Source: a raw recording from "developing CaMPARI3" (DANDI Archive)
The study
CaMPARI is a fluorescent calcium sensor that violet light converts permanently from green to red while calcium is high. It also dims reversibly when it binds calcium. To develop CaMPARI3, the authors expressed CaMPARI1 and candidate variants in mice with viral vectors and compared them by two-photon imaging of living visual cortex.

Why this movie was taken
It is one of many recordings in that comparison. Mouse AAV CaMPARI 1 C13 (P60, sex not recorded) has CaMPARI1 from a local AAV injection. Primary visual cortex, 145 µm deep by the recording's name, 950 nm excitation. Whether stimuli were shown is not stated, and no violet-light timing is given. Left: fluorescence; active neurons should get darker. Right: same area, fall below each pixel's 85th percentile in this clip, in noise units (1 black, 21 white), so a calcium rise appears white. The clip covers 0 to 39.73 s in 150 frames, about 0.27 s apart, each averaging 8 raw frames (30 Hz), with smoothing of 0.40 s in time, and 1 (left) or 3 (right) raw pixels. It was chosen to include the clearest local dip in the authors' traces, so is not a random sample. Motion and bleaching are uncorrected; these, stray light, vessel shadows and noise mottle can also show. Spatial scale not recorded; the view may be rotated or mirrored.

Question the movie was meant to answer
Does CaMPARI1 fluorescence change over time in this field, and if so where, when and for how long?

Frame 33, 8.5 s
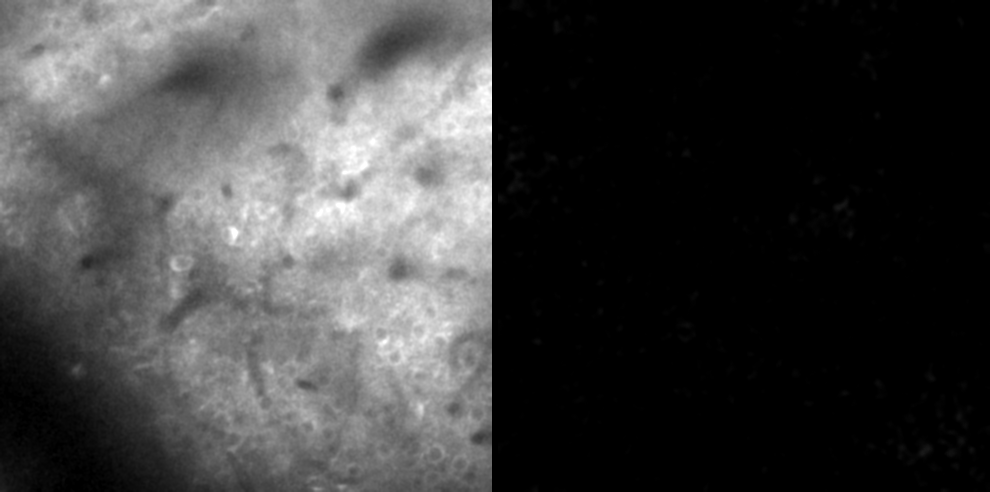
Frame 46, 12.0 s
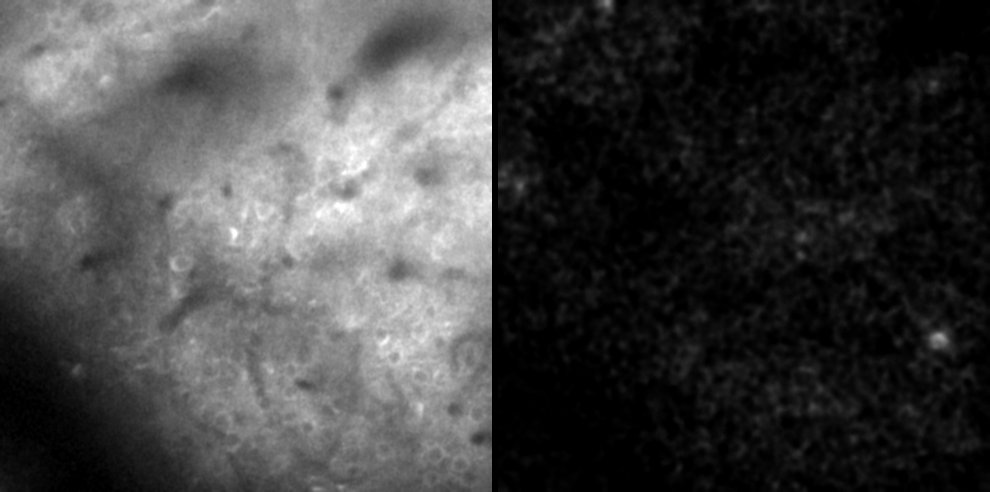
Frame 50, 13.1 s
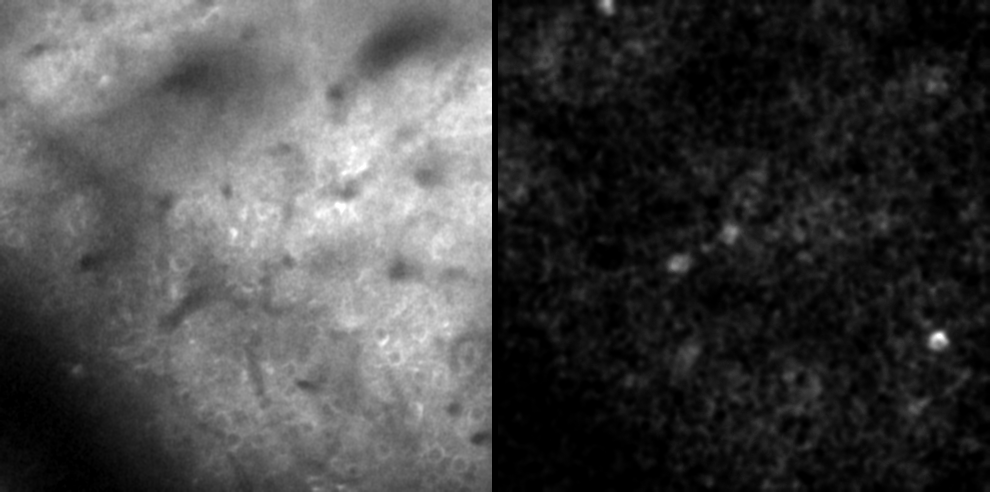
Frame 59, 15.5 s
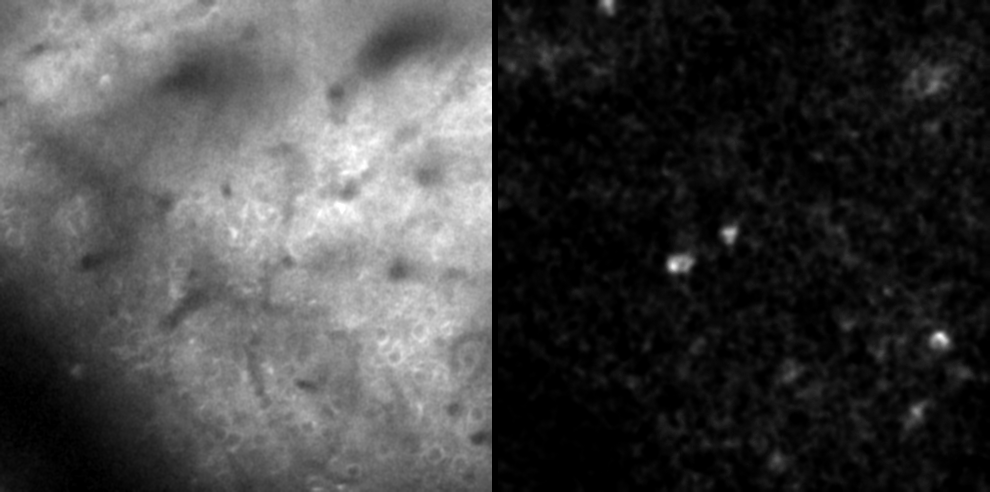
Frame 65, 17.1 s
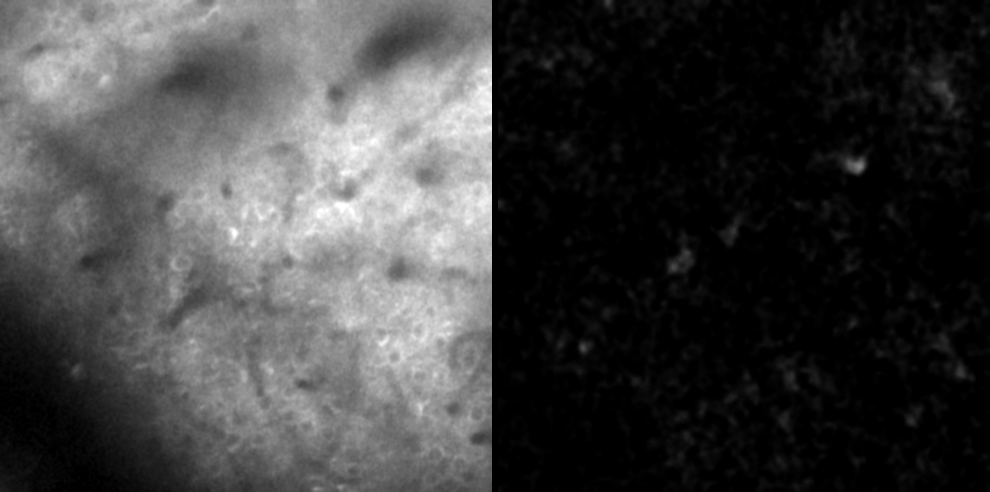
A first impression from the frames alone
A neuron fires out of phase with the shared drive, at the same delay 24 s apart. Seen: the same site dims alone, starting near 5.3 and 29.5 s, while the dominant neuron is recovering or at rest. Both starts are about 6.5 s after a shared onset (the first extrapolated), with no similar event at the same delay in the cycle between. Inference: possibilities include a late response to particular stimuli, release from suppression, a second unlogged stimulus in the cycle, or chance spontaneous bursts. If a stimulus lasts about 4 s, the delay is long for a simple OFF response.

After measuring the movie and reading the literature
One neuron fires between the shared visual responses
In mouse visual cortex, one nerve cell twice became active in the quiet gap between the whole field's regular responses, at nearly the same point in the 12-second cycle, but two events are too few to tell a delayed response from chance firing.

CaMPARI1 dims when calcium rises. In this field the whole image dims every 12 s, and one strong neuron follows. The first reader picked out another cell that dims in the gaps.

What cannot be tested comes first: the clip holds 3 complete gaps, no stimulus record and no stimulus-free control, so two events cannot show locking.

The observation holds. The soma at y 338, x 384 dims by 9.9% (peak 6.4 s) and 13.3% (peak 30.7 s), against 0.9% fluctuation elsewhere. Both footprints lie on one cell body, correlation 0.76. Drift, saturation and repeated frames do not explain them. They are in the left panel as well, so the right panel's baseline did not create them. There are exceptions. The gap between has no event. A small distant site dims in the second event's gap. Late in the clip the cell's mask falls 3.8% during the drive, probably from a neighbour about 10 px below, but a weak response of this cell is not excluded.

The firmest result is the clock. Placed on recording time, the field in all six movies, from four animals, dims at 19 of 19 scorable nominal onsets, starting near 8 s plus multiples of 12 s; phases agree far beyond chance, even with one movie per animal. The drive is externally timed. That it is a 4 s grating and 8 s gray is inferred from an earlier CaMPARI1 paper, PMC9871923; the archive stores no timing.

On that clock the cell's two onsets come 6.8 and 7.0 s after nominal drive start. The match is suggestive but weak. Gap events are 6 of 43 here and 13 of 30 in the sister movie; 22 of 109 pairs from different gaps match within 0.4 s. Random placement would match in about 7-11%. The cell was chosen after looking, and the excerpt was chosen for a clear dip.

I favour ongoing firing with a coincidental delay (about 60%), then a late or stimulus-specific response (about 30%). A cell in the sister movie with two post-offset events keeps the second open, though its delays differ by 0.8 s. Release from suppression loses support: the cell was not relatively brighter in the drives before its events, and was in the drive that no event followed. A second unlogged stimulus is unlikely.

No source paper was found. The nearest opened result, PMC4537103, is a shorter late response after a brief flash. What is left as new is one cell with two events, its cause untested. Sorting the remaining cycles of this recording by stimulus would decide it.

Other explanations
1. Late response locked to stimulus offset or to certain stimuli (about 30%).
For: delays agree within 0.2-0.4 s and the drive is externally timed. A cell in rec_15977341 fires soon after the inferred offset in two successive gaps.
Against: absent in 1 of 3 complete gaps; n = 2; about 3 s after the inferred offset is long for a simple OFF response. Stimulus identity is unknown, so selectivity cannot be tested.

2. Release from suppression (about 4%; a mechanism for rival 1).
Against: the cell/ring ratio is not raised in the drives before the two events (means -0.9% and -0.6%). It is raised in drive 18 (mean +0.8%), which no event follows. Drive 17 is only partly in the clip.

3. Second unlogged stimulus in each cycle (about 2%).
Against: one main peak of onsets at 0-2.5 s and only scattered gap onsets in the main movie. rec_15977341 has more gap onsets, but spread over 4.6-8.8 s.

4. Two neighbouring cells (about 3%).
For: footprints differ in shape. Against: 3.2 px separation, correlation 0.76, drift below 0.4 px.

5. Motion, focus, bleaching, averaging or display (below 1%).
The dips are in the left panel too, so the right panel's per-pixel 85th-percentile baseline did not create them. Averaging of 8 frames and 0.40 s smoothing widen events and advance onset, but cannot place a dip in one soma. The excerpt was chosen for the clearest local dip, so event rates are biased and do not describe the whole recording.

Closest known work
PMC9871923 (opened, passages): CaMPARI1 dimming in V1 at 950 nm and 30 frames/s, 4 s gratings with 4 or 8 s gray. Same: sensor, settings, probably protocol. Differs: scores the stimulus window; no gap activity in the passages read.

PMC4537103 (opened, passages): nearest result. A brief grating flash in awake mouse V1 evokes an early and a late response, the late one starting hundreds of ms later and lasting about 2 s. Same: late activity after a stimulus. Differs: shorter delay, brief flash, and an early response first. Left as new here: only one cell with 2 events about 7 s after drive onset, locking untested.

PMC4338011 (search abstract only): spontaneous and evoked calcium activity in mouse V1, awake and under isoflurane. Same: activity without a stimulus. Differs: not CaMPARI; no fixed delay mentioned.

PMC7728401 (search abstract only): separating evoked from spontaneous activity in calcium imaging, including mouse visual cortex.

PMC6202339 (search abstract only): CaMPARI2; states that CaMPARI1 has slow kinetics.

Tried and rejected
- Drift, saturation, surround and repeated frames as causes: rejected.
- Two neighbouring cells: disfavoured.
- Fixed-threshold event detector: swamped by noise in three movies, with hundreds of events spread over all phases. A noise-scaled detector replaced it; opposite-sign peaks were counted as a false-positive guide.
- An 8 s cycle: power 0.01-0.11, against 0.54-0.86 at 12 s.
- Additive monitor light as the cause of the shared dimming: the dark corner falls by about 9 raw units and the bright area by about 97, so not a uniform offset. Multiplicative or blood-related dimming of part of the field signal is not excluded.
- Same cell 30 um shallower: no clear event.
- Correction to my first draft: I had written that the cell's ratio stays within about 2% during the drive and creeps up before event 1. A check shows -3.8% in drive 20 and no raised mean in the visible part of drive 17.
- My first pair test included pairs from the same gap; repeated with different gaps only, with a similar result.

